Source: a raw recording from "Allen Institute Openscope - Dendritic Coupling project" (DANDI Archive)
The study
Awake, head-fixed mice free to run on a wheel watch Gabor-patch sequences and natural movies that became familiar through habituation and are violated in later sessions. A dual-beam two-photon mesoscope images two depths of a visual cortical area at once, to study coupling between apical dendrites and cell bodies.

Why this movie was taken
It is one of many such recordings, not chosen for what it shows, and may be uneventful. Female mouse 641331 (Rbp4-Cre;Camk2a-tTA;Ai93, 182 days old), posteromedial visual area; GCaMP6f in layer 5 pyramidal neurons, brighter when calcium rises with activity. Left: nominal depth 19 µm, aimed at apical dendrites. Right: 370 µm, aimed at cell bodies. A bright cell can ghost at the same spot in the other panel. The clip runs 0 to 39.56 s (135 frames; 6.8 Hz raw, 2 averaged per frame, then smoothed with a 3-frame running mean, so fast events are blurred). Motion-corrected by the authors; fixed contrast, set separately per panel. Scale not recorded. Gabor sequences ('rotate' block: four 0.3 s images, then 0.3 s blank, every 1.5 s) run throughout; violating sequences at 7.9-10.6 s and 34.9-39.1 s. Mean running speed per 2 s bin is 0-4 cm/s.

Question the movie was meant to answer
Does activity in the dendritic and somatic planes, and its coupling, differ between regular and pattern-violating sequences?

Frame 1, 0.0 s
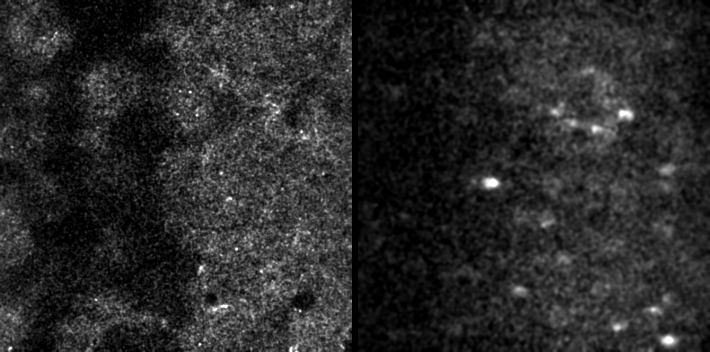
Layer 5 pyramidal neurons of the posteromedial visual area are being sampled at both ends: somata near 370 µm, and apical tufts near the pia. In other work, basal and perisomatic dendrites receive much of the feedforward and local drive, while layer 1 tufts receive feedback from higher areas. Back-propagating spikes and dendritic calcium spikes can link the two compartments. The experiment asks whether breaking a learned Gabor sequence changes activity at either depth, or its coupling. The two planes need not contain the same neurons.

The clip opens during regular sequences, and activity looks sparse. In the deep plane a few compact profiles have high GCaMP6f signal, including a lone one and a cluster joined by fainter, process-like signal; these are probably somata and thick dendrites, while most of the population stays near background. Near the pia, only scattered puncta and short segments, probably tuft branches, rise above diffuse neuropil. A broad dark band there is probably a surface vessel, which may also dim the tissue beneath it, so silence on that side is not evidence of inactive cells. Small round dark gaps are probably vessels in cross-section. One frame cannot separate a calcium transient from strong resting expression.

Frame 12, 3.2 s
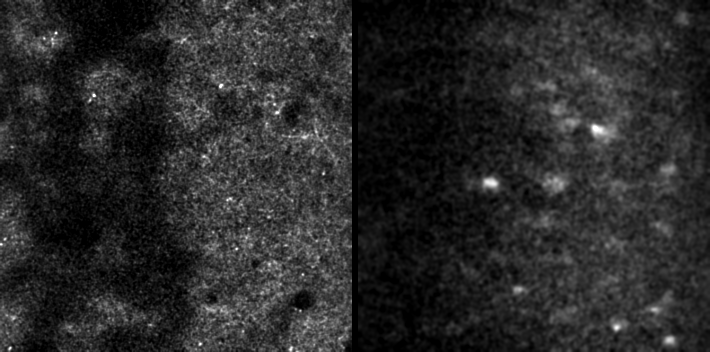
Individual layer 5 neurons are turning on and off at different times, as expected when each cell fires its own brief bursts rather than the whole population responding together. One cell at the edge of the deep cluster loses its GCaMP6f signal within about 1.2 s, consistent with calcium being cleared after firing stopped before or near the start of the clip. At 1.5-2.1 s a neighbour brightens and then fades, a faint soma on the sparse side of the field peaks near 1.8 s, and by 3.2 s another cell between the cluster and the lone cell is rising. The lone cell stays bright, then dims modestly.

Because cluster members change separately, they are probably several neurons rather than one connected cell, as the first note's wording could suggest. One shows a ring with a dark centre, the usual look of a soma whose nucleus excludes the indicator.

Near the pia, short tuft segments fade by 1.2 s and a branched process stands out at 3.2 s, either from dendritic calcium or a slight focal shift. No soma-tuft pairing is evident.

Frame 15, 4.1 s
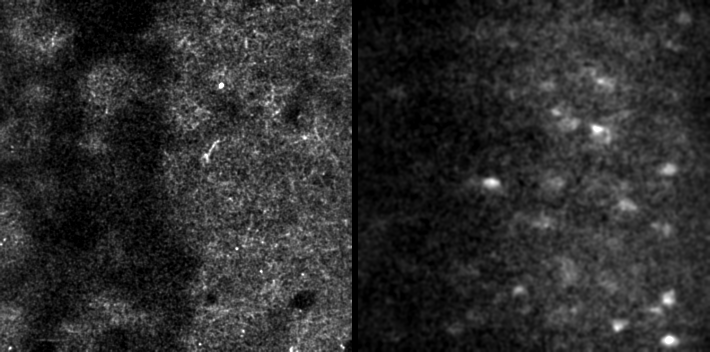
Several layer 5 neurons begin calcium rises while another ends one, so activity passes among different cells rather than rising across the whole population. The cell that was rising at 3.2 s holds its signal to 3.5 s, then fades by 4.1 s, probably as firing stops and calcium is cleared. A soma near the field's edge brightens by 3.5 s and stays high, another strengthens more gradually, the lower corner soma recovers, and a fourth, between them and the fading cell, emerges mainly at 4.1 s. These staggered onsets, all during regular sequences, are a baseline for the later violations.

Near the pia, one short tuft segment is visible along its length from 3.5 to 4.1 s at a flat, unchanging brightness, while the branched process seen earlier weakens. A flat step exactly three frames long is what the running mean makes of something present for only about 0.3 s. That is brief for a GCaMP6f transient, so a small focal shift is at least as likely as dendritic calcium. A compact round profile nearby brightens more gradually, which local calcium could explain. No parent soma can be identified, so the overlap in time does not show coupling.

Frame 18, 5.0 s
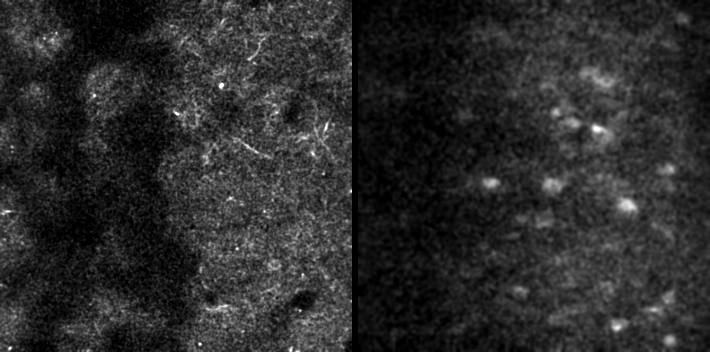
In the deep plane, different layer 5 neurons keep taking over the activity during regular sequences. One soma brightens steadily through 5.0 s, and its gradual rise suggests continued firing adding calcium faster than it is cleared. A neighbour, probably the one that faded by 4.1 s, recovers from 4.4 s with a hollow centre, consistent with a second burst in the same cell. Meanwhile the lone cell and several somata near the field's edge dim, probably as calcium is cleared.

Near the pia, the short tuft segment is gone by 4.4 s, faster than GCaMP6f decay would allow. Two slender branches in different parts of the field then appear together at 4.4 s and stay for three frames, with other branches emerging between them. Separate dendrites switching on and off in step, each for about the length of the running mean, are better explained by a small focal shift than by dendritic calcium. The overlap with the somatic rises is therefore not evidence of coupling.

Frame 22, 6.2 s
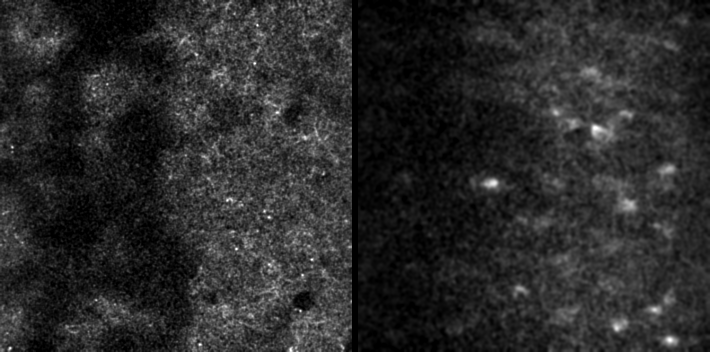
Layer 5 firing keeps shifting between cells during the regular sequences. The hollow-centred soma that recovered from 4.4 s fades almost to background by 5.6 s, a plausible rate for GCaMP6f once a brief burst ends. The steadily brightening soma instead peaks at 5.3-5.6 s and dims from 5.9 s, suggesting longer firing. Beside the cluster, another neuron appears at 5.3 s, peaks at 5.9 s and is fading at 6.2 s, while one in the far corner of the field strengthens. These opposite, staggered changes favour cell-by-cell activity, although the cluster's brightest soma looking more ring-like at 6.2 s could partly reflect focus.

Near the pia, many scattered tuft segments weaken together by 5.3 s just as two short segments beside the smaller lower vessel light up, in the same places as at the start of the clip; most are gone by 6.2 s. The larger lower vessel gap also changes from elongated at 5.0-5.3 s to rounder, which dendritic calcium cannot explain. This strengthens the case for a focal shift, so neither the dimming nor the new segments are evidence of coupling.

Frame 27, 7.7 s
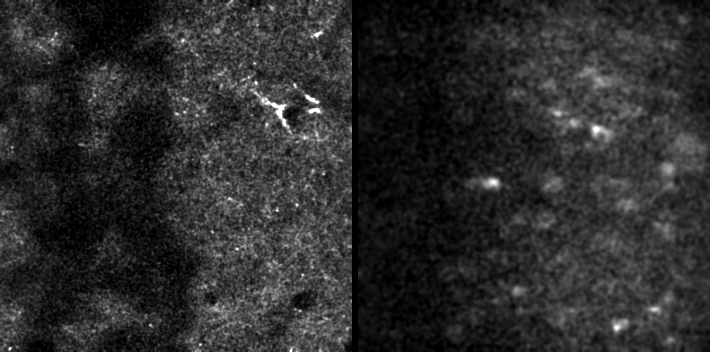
One apical tuft probably enters a strong calcium event before the violation, which begins only at 7.9 s. Beside a vessel gap, a branch point that is faint at 6.5 s brightens at 6.8 s together with two segments across the gap and a more distant segment, and all remain high to 7.7 s as thinner beaded branches emerge. In V1, tuft branches of one layer 5 neuron are almost always active together (PMC6974354), so this shared rise suggests a single neuron's tuft, lit by a dendritic calcium spike or back-propagating bursts; the running mean prevents reading a direction of spread. The surrounding tissue changes little, so focus explains so large a local rise poorly.

In the deep plane, a broad, hazy profile, probably an out-of-focus soma, emerges at about 7.4 s near the field's edge, some 0.6 s after the tuft, and is still rising at 7.7 s. Deep crosstalk from the tuft is only a faint ghost at the branch point's own position, well away from this profile, so the hazy cell is a real candidate parent, though one shared onset proves nothing. Other deep neurons change separately: the far-corner soma loses most of its signal by 6.8 s and the lone cell recovers from 7.4 s.

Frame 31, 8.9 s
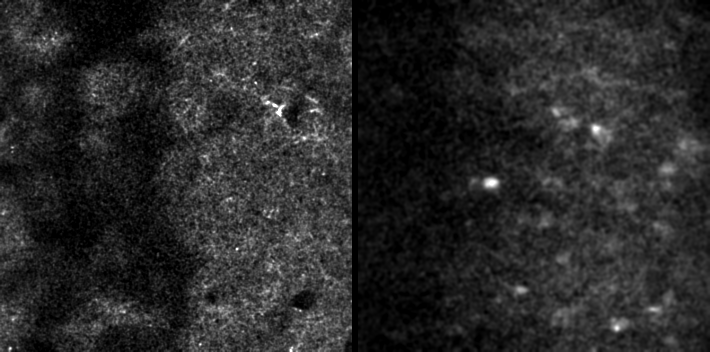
The tuft event winds down during the first second of the violation, so this dendritic activity began before the unexpected pattern and fades while it is on. The branches stay strong to 8.3 s, weaken by 8.6 s, and by 8.9 s the two segments across the vessel gap are at about half their peak, while the branch point keeps nearly three quarters of its own. Holding its signal for about 1.5 s, longer than one brief GCaMP6f transient, suggests repeated or prolonged calcium entry, then clearance. The branch point may outlast its branches because it is thicker and clears calcium more slowly; focal drift could add to the difference.

The hazy deep profile does not fade with the tuft. It reaches its plateau at 8.0-8.3 s and holds it through 8.9 s, as a soma would if it clears calcium more slowly than thin branches; in V1, somatic calcium signals do rise and fall more slowly than dendritic ones (PMC6974354). Other layer 5 somata show no shared surge: the lone cell, rising since 7.4 s, peaks near 8.6 s while several weaker somata dim. One delayed overlap does not establish coupling.

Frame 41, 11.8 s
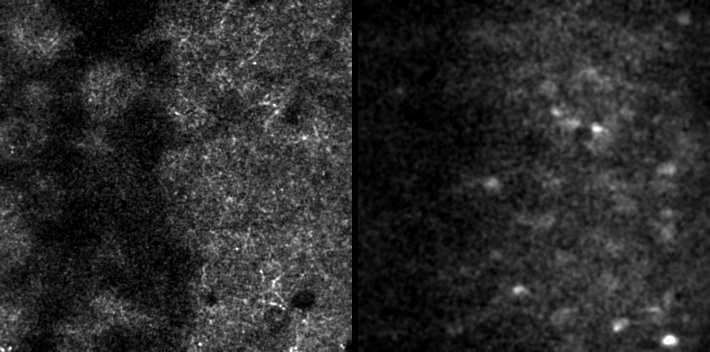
Three layer 5 somata become active during the later part of the violation, on separate schedules rather than as a shared surge. The upper corner soma appears by 9.4 s, peaks at 10.0 s and fades from 10.3 s. A weakly visible cell jumps by 10.0 s, peaks at 10.3-10.6 s and dims markedly by 11.2 s, consistent with a short burst followed by calcium clearance. The lower corner soma rises from 9.4 s and is still strong at 11.8 s, after the violation ended at 10.6 s, suggesting continued firing. The lone cell dims throughout. One violation and similar staggered onsets beforehand cannot show that surprise drove these cells.

Near the pia, the main tuft is quiet by 9.7 s, with only a residue at its branch point. The hazy deep profile holds to 9.2 s and falls to half only by about 10.3 s, roughly 1.3 s after the tuft's segments did. A soma clearing calcium more slowly than its tuft, or firing on after it, would behave this way. By 11.8 s, fine branches appear in several unrelated places, most clearly beside the lower vessel gap; focal drift probably contributes, though local dendritic calcium remains possible.

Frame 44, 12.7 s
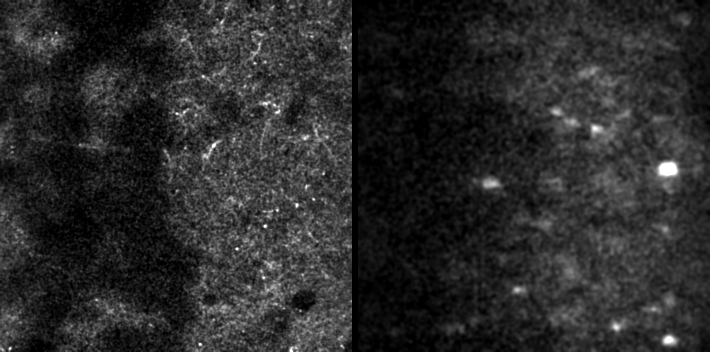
A layer 5 soma near the field's edge fires what is probably a strong burst about 1.5 s after the violation ended. It is faint at 11.8 s, bright by 12.1 s and the strongest cell in the plane from 12.4 s, with no decline by 12.7 s. The running mean stretches its onset and pulls it up to a frame early, so calcium probably jumped faster, and slightly later, than it appears. Its neighbours stay weak while the lower corner soma dims, favouring one cell's activity over a population response or focus change. Because regular sequences have resumed, a delayed effect of the violation cannot be separated from ordinary firing.

Near the pia, one slender branch strengthens to 12.4 s and then weakens, while a separate short segment appears at 12.4 s and brightens slightly further. The same two structures appeared between 3.5 and 5.0 s in the opposite order, as they would if the tissue slid through focus the other way. With branches beside the lower vessel gap largely vanishing and puncta emerging elsewhere, focal drift is the likelier cause, though brief dendritic calcium may add to it. The bright soma leaves at most a faint ghost in the tuft plane, so crosstalk does not explain the branches, and the overlapping timing does not establish coupling.

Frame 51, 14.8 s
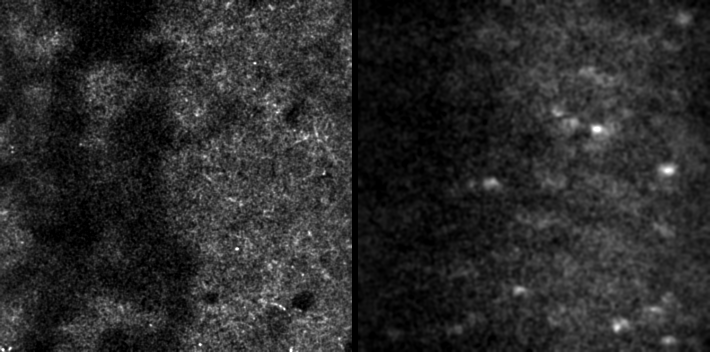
The strongly active layer 5 soma near the field's edge winds down during regular sequences. Its GCaMP6f signal holds through 13.0 s, then falls gradually, halving by about 14.8 s. That is slow for recovery from one brief burst, so a large calcium load or continued sparse firing probably prolongs it. The lower corner soma drops sooner, losing most of its signal by 13.6-13.9 s. The upper corner soma active during the violation fires again, appearing at 13.3 s, peaking at 13.6-13.9 s and fading by 14.8 s, so that cell needs no violation. A neuron touching the cluster's brightest soma also rises from 13.6 s and then recedes.

Near the pia, the bright segment and several distant branches disappear together by 13.6 s, which focal drift explains at least as well as calcium clearance. From 14.5 s a beaded branch re-emerges beside the lower vessel gap, about where branches appeared at 11.8 s. It lights up while the brightest soma is declining, so the two give no sign of coupling.

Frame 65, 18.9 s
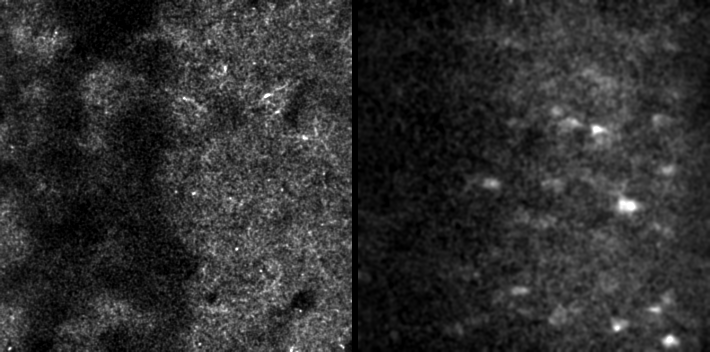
A layer 5 soma probably fires a strong burst between 18.3 and 18.9 s: only a faint profile at 17.4 s, it becomes the plane's brightest compact cell, with a short extension that may be a proximal dendrite. It is the same soma that brightened steadily at 4-5.6 s. The lower corner soma, faint at 16.2-16.8 s, is bright again by 17.4 s, suggesting another burst. The edge soma that peaked earlier keeps declining. These differing histories again favour cell-by-cell activity during regular sequences.

Near the pia, a network of fine branches beside the upper vessel gap brightens at 18.9 s. It is not the tuft that lit up before the violation: that tuft's thick branch point, the two segments across the gap and the distant segment all stay at background. The hazy deep profile that accompanied that tuft is silent too.

The fine branches rise within the running mean's blur of the somatic burst, but they were not lit in the same soma's first burst, unrelated branches brighten elsewhere, and the lower vessel gap elongates at the same moment. A focal shift therefore explains them at least as well, and the match is weak evidence of coupling.

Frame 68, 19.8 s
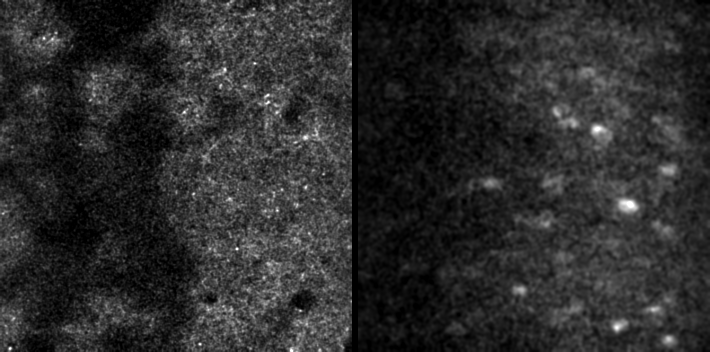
The soma that began bursting before 18.9 s reaches its strongest GCaMP6f signal around 19.2-19.5 s and starts to dim by 19.8 s, probably as firing slows and calcium clearance takes over. Its short extension fades sooner. The lower corner soma also dims, from 19.5 s, while most other layer 5 cells hold steady during these regular sequences.

Near the pia, the fine branches beside the upper vessel gap hold to 19.2 s, weaken by 19.5 s and are mostly reduced to puncta by 19.8 s, ahead of the soma's decline. Thin dendrites can clear calcium faster than a soma, so this order alone would fit coupling, but focus offers a stronger explanation: the lower vessel gap goes from elongated at 19.2 s to rounder by 19.8 s as the branches leave, a combination also seen at 5.3-6.2 s. A star-shaped branching below the upper gap stays visible, as it has through most of the clip, so it is probably resting structure. The thick tuft of the earlier event remains silent, so this was no second activation of that arbor.

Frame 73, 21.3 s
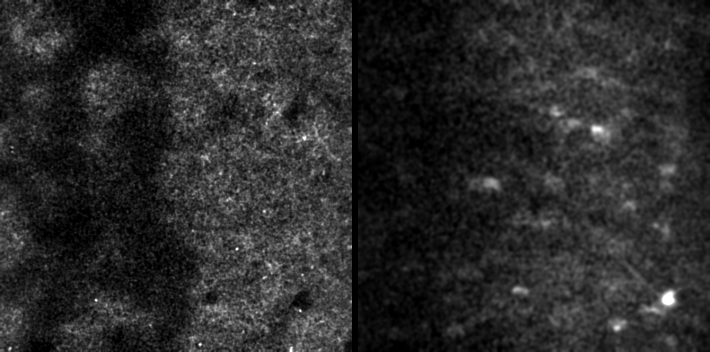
Another layer 5 soma, near the field's edge, probably fires a strong burst as the previous one falls quiet. It is barely visible at 20.4 s, rises from 20.7 s and becomes the plane's brightest cell by 21.3 s; it is the soma that brightened at 3.5-4.1 s, now more strongly. A thin, straight process pointing to it emerges at 21.0-21.3 s, probably a basal or oblique dendrite filled with calcium by back-propagating spikes. The earlier burster fades steeply to a faint profile by 21.0 s, as expected for GCaMP6f once firing stops. The lone cell brightens slightly around 20.4-20.7 s, and the lower corner soma fades.

Near the pia, nothing follows the new burst: the fine branches beside the upper vessel gap stay near their resting level and the thick tuft is silent. A strong somatic burst without a visible tuft event is unsurprising, because its dendrites may lie outside the field, and because many somatic events in V1 layer 5 neurons fade before reaching the tuft (PMC6974354). The lower vessel gap looks rounder at 21.3 s, but the soma lies directly below it, so a faint ghost of the bright cell probably contributes.

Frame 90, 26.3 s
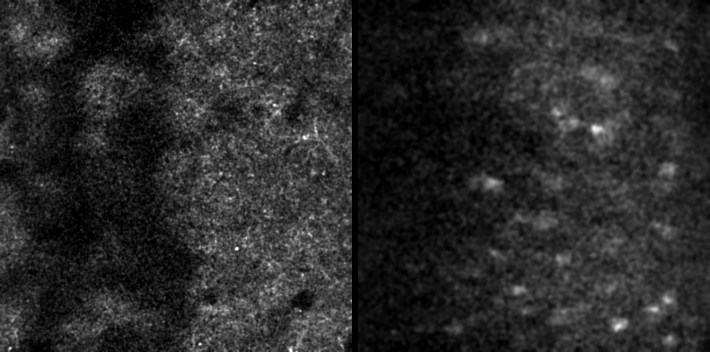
The lone layer 5 cell becomes the most active cell in the deep plane as the edge soma's burst ends. The edge soma's GCaMP6f signal drops by 22.1 s and is weak by 23.0 s. Its thin process is already gone by 22.1 s, as expected if a small-volume dendrite clears calcium sooner, though slight focal drift could also hide it. The lone cell rises from 21.6 s, peaks at 22.1 s, dips, peaks again at 23.6 s and stays raised to about 25.4 s before falling to a dim profile by 26.3 s. Two peaks over nearly 4 s are too long for one brief GCaMP6f transient, so it probably fired repeatedly, here during regular sequences. A hazy profile above the cluster swells at 25.1-25.4 s, probably an out-of-focus cell.

Near the pia, fine branches by the upper vessel gap sharpen from 24.5 s and remain visible at 26.3 s as the lone cell dims, giving no sign of coupling. The thick tuft of the earlier event stays silent throughout the lone cell's activity, so the lone cell is an unlikely parent for it.

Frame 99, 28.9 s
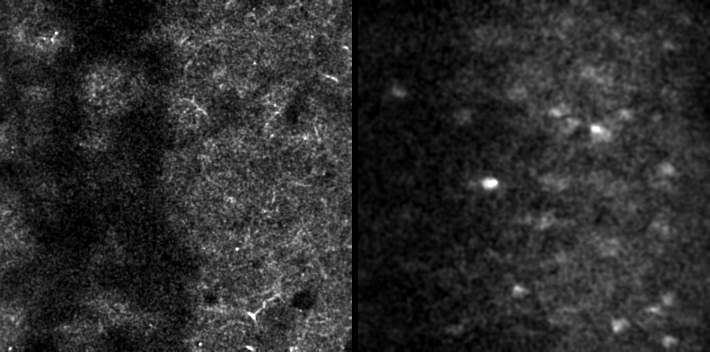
Two layer 5 somata near the field's edge fire first, and the lone cell follows with a new burst. The edge soma that burst at 21 s is active again at 26.6-27.2 s together with the lower corner soma, and both have dimmed by 28.3 s. The lone cell's GCaMP6f signal is low at 27.2 s, jumps by 28.0 s and is still climbing at 28.6-28.9 s, suggesting continued firing. A faint soma on the sparse side of the field also emerges from 28.0 s. All of this occurs during regular sequences, so no violation was needed.

Near the pia, a forked dendrite beside the lower vessel gap, absent at 27.8 s, appears at 28.0 s, is strongest at 28.3-28.6 s and weakens by 28.9 s. Its isolated onset could be local calcium entry, but its few-frame life is close to the length of the running mean, scattered puncta come and go around 27.2-27.8 s and distant segments emerge by 28.9 s, so a focal shift is at least as likely.

The fork's onset coincides with the lone cell's within the running mean's blur, yet no such fork appeared during the lone cell's longer activity at 22-25 s, which weakens the pairing.

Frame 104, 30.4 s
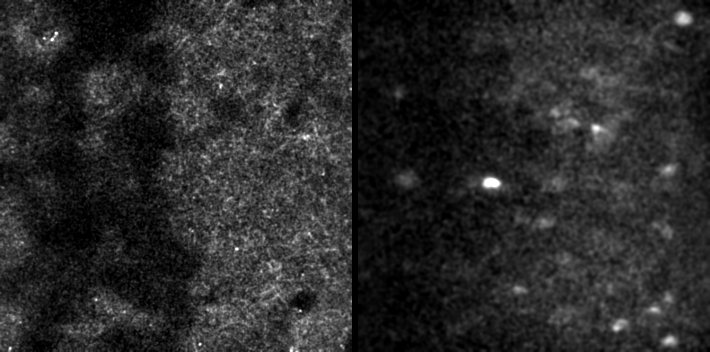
The lone layer 5 cell keeps firing, probably repeatedly, as the fork that coincided with its onset drops out of view. The cell's GCaMP6f signal strengthens from 29.2 s and stays very high at 30.4 s, so calcium entry still matches or exceeds clearance, although the brightest part of the cell is at the display's ceiling and hides any ripples. Other somata follow separate schedules: the lower corner soma brightens from 29.2 s, peaks at 29.5 s and dims by 30.4 s, while the upper corner soma, active twice before, appears at 30.1 s and strengthens. A faint, broad soma on the sparse side also emerges at 30.1 s as another there fades.

Near the pia, the fork is almost gone by 29.2 s, rather abrupt for GCaMP6f decay alone, and several distant branches thin and vanish by 29.8 s, which points to a focal shift. With the soma still rising, the matching onsets offer little support for coupling. Regular sequences continue.

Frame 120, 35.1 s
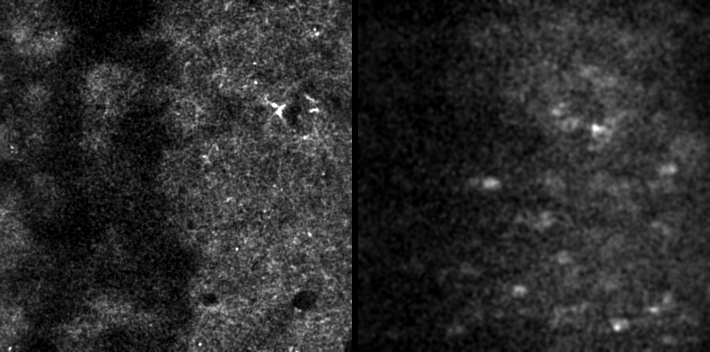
The tuft around the upper vessel gap undergoes another strong calcium event close to the second violation's start at 34.9 s. Only faint puncta mark its site at 33.7-34.2 s; the branch point and segments show at 34.8 s and are bright by 35.1 s, with the layout of the 6.8-8.3 s event. Surrounding neuropil and the lower vessel gap change far less, so focus alone is an unlikely cause, and the recurrence suggests one arbor active as a unit. Allowing for the running mean, the main jump falls at about 35.1 s. In a related Gabor design only the fourth image of a violating sequence is unexpected (PMC10192216); if that holds here, the tuft lit up before anything surprising was shown.

The hazy deep profile at the field's edge, silent since the first event apart from slight fluctuations, starts to rise with the tuft and is faintly visible at 35.1 s. Other layer 5 somata do not join: the lone cell falls gradually from 31.9 s to a modest signal by 34.2 s, consistent with firing ending and calcium clearing, and the upper corner soma fades by 32.8 s. The neuron touching the cluster's brightest soma peaks at 33.4 s, then weakens.

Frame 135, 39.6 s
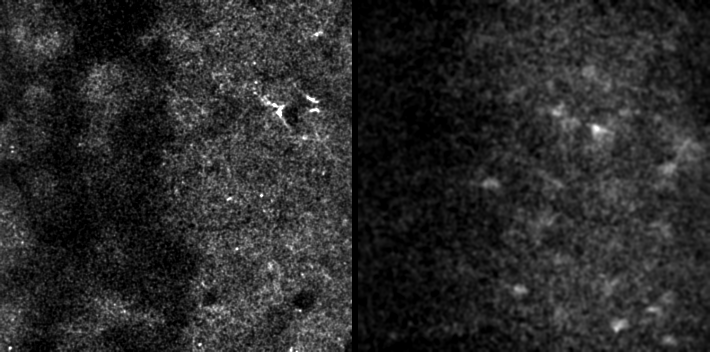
The apical tuft around the upper vessel gap goes through a full calcium event during the violation and starts another just after it ends. Its branch point and beaded branches are strongest at 35.7-36.0 s, fall to about half by 36.6 s and are nearly silent by 37.5-38.1 s, although the violation lasts to 39.1 s; they rise again from about 39.0-39.3 s and are bright at 39.6 s. The activity therefore does not track the unexpected pattern. Short segments beside the smaller lower vessel appear at 36.3-36.6 s, as at the clip's start and at 5.3 s, so focus still drifts.

The hazy profile at the field's edge follows the tuft again: it reaches its plateau by 36.0 s, outlasts the tuft to 37.2 s, fades by 38.4 s and climbs once more from 39.3 s. No other deep cell follows all three tuft events, and a soma clearing calcium more slowly than thin branches would behave this way, making it the best candidate parent, though no dendrite connects them. Other layer 5 cells act separately: the lone cell strengthens modestly to 36.6-37.2 s, a cluster neighbour peaks at 37.2-37.8 s and the lower corner soma at 38.4 s.

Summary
Layer 5 pyramidal neurons join deep somata to apical tufts near the pia, so calcium at both depths can report local firing, dendritic spikes or their interaction. Somatic activity stayed sparse and staggered throughout. Different somata probably fired strong bursts from 12.1, 18.6 and 20.7 s; two of these had been active earlier, and both corner somata fired repeatedly. The lone cell stayed active longer, at about 21.6-25.4 and 28-32 s. GCaMP6f then dimmed as calcium cleared.

Near the pia, one branched arbor beside the upper vessel gap lit up strongly from 6.8 to 8.9 s, from 35 to 36.6 s, and again at 39.3-39.6 s. Its repeated layout, and branches that rise and fall together (r = 0.92-0.97), suggest one neuron's tuft, driven by dendritic calcium spikes or back-propagating bursts. Finer branches beside it at 18.9 s were a different structure. A hazy deep profile, probably an out-of-focus soma, brightened with all three tuft events and was otherwise nearly silent. Many fainter tuft segments came and went with probable focal drift, and the dark band limits what can be seen beneath it.

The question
This movie does not answer the question clearly; it offers partial, descriptive evidence. Somata showed no shared surge in either violation (7.9-10.6 and 34.9-39.1 s): mean somatic signal was ordinary in the first and, in the second, lower than in any regular stretch of equal length. With one such stretch this may be chance. The bursts from 12.1, 18.6 and 20.7 s came during regular sequences. The tuft was active in both violations, but its first event began at 6.8 s, before the pattern broke; its second began within about 0.3 s of 34.9 s and faded well before the violation ended; its third began at about 39.3 s, after the violation. Soma-tuft coupling is supported for one candidate pair, inside and outside violations: the hazy profile follows the tuft (r = 0.72, against at most 0.36 when the traces are shifted in time). It is not proven, since no connecting dendrite is visible. Three events and two violations cannot show whether coupling differs with surprise.

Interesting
1. The tuft's branches repeatedly light together (7.7, 35.1, 39.6 s), and the hazy profile outlasts the two complete events by about 1 s. In V1, almost every tuft event is also seen in its soma, whose calcium signals are slower (PMC6974354), so this could be one neuron. I am confident of a shared arbor, and moderately so of its parent. Tracing the dendrite through a z-stack, with faster imaging and many more events, would test this.

2. Some somata fire brief bursts while the lone cell stays active for seconds. This could reflect different layer 5 cell types or simply different inputs. The contrast is clear, its cause is not. Retrograde labelling of projection targets, combined with longer recordings, could separate these.

3. Some tuft segments look like focus, not firing. The lower vessel gap is elongated and then rounder as branches vanish (5.3 to 6.2 and 19.2 to 19.8 s), and two branches appear in opposite order at 3.5-5.0 and 12.1-13.0 s, as if the tissue slid through focus in opposite directions. Focal drift is likeliest, but changes in vessel diameter are possible, and a faint ghost of a bright soma probably alters the gap at 21-22 s. A calcium-independent structural marker and labelled plasma would show which tuft disappearances are real.

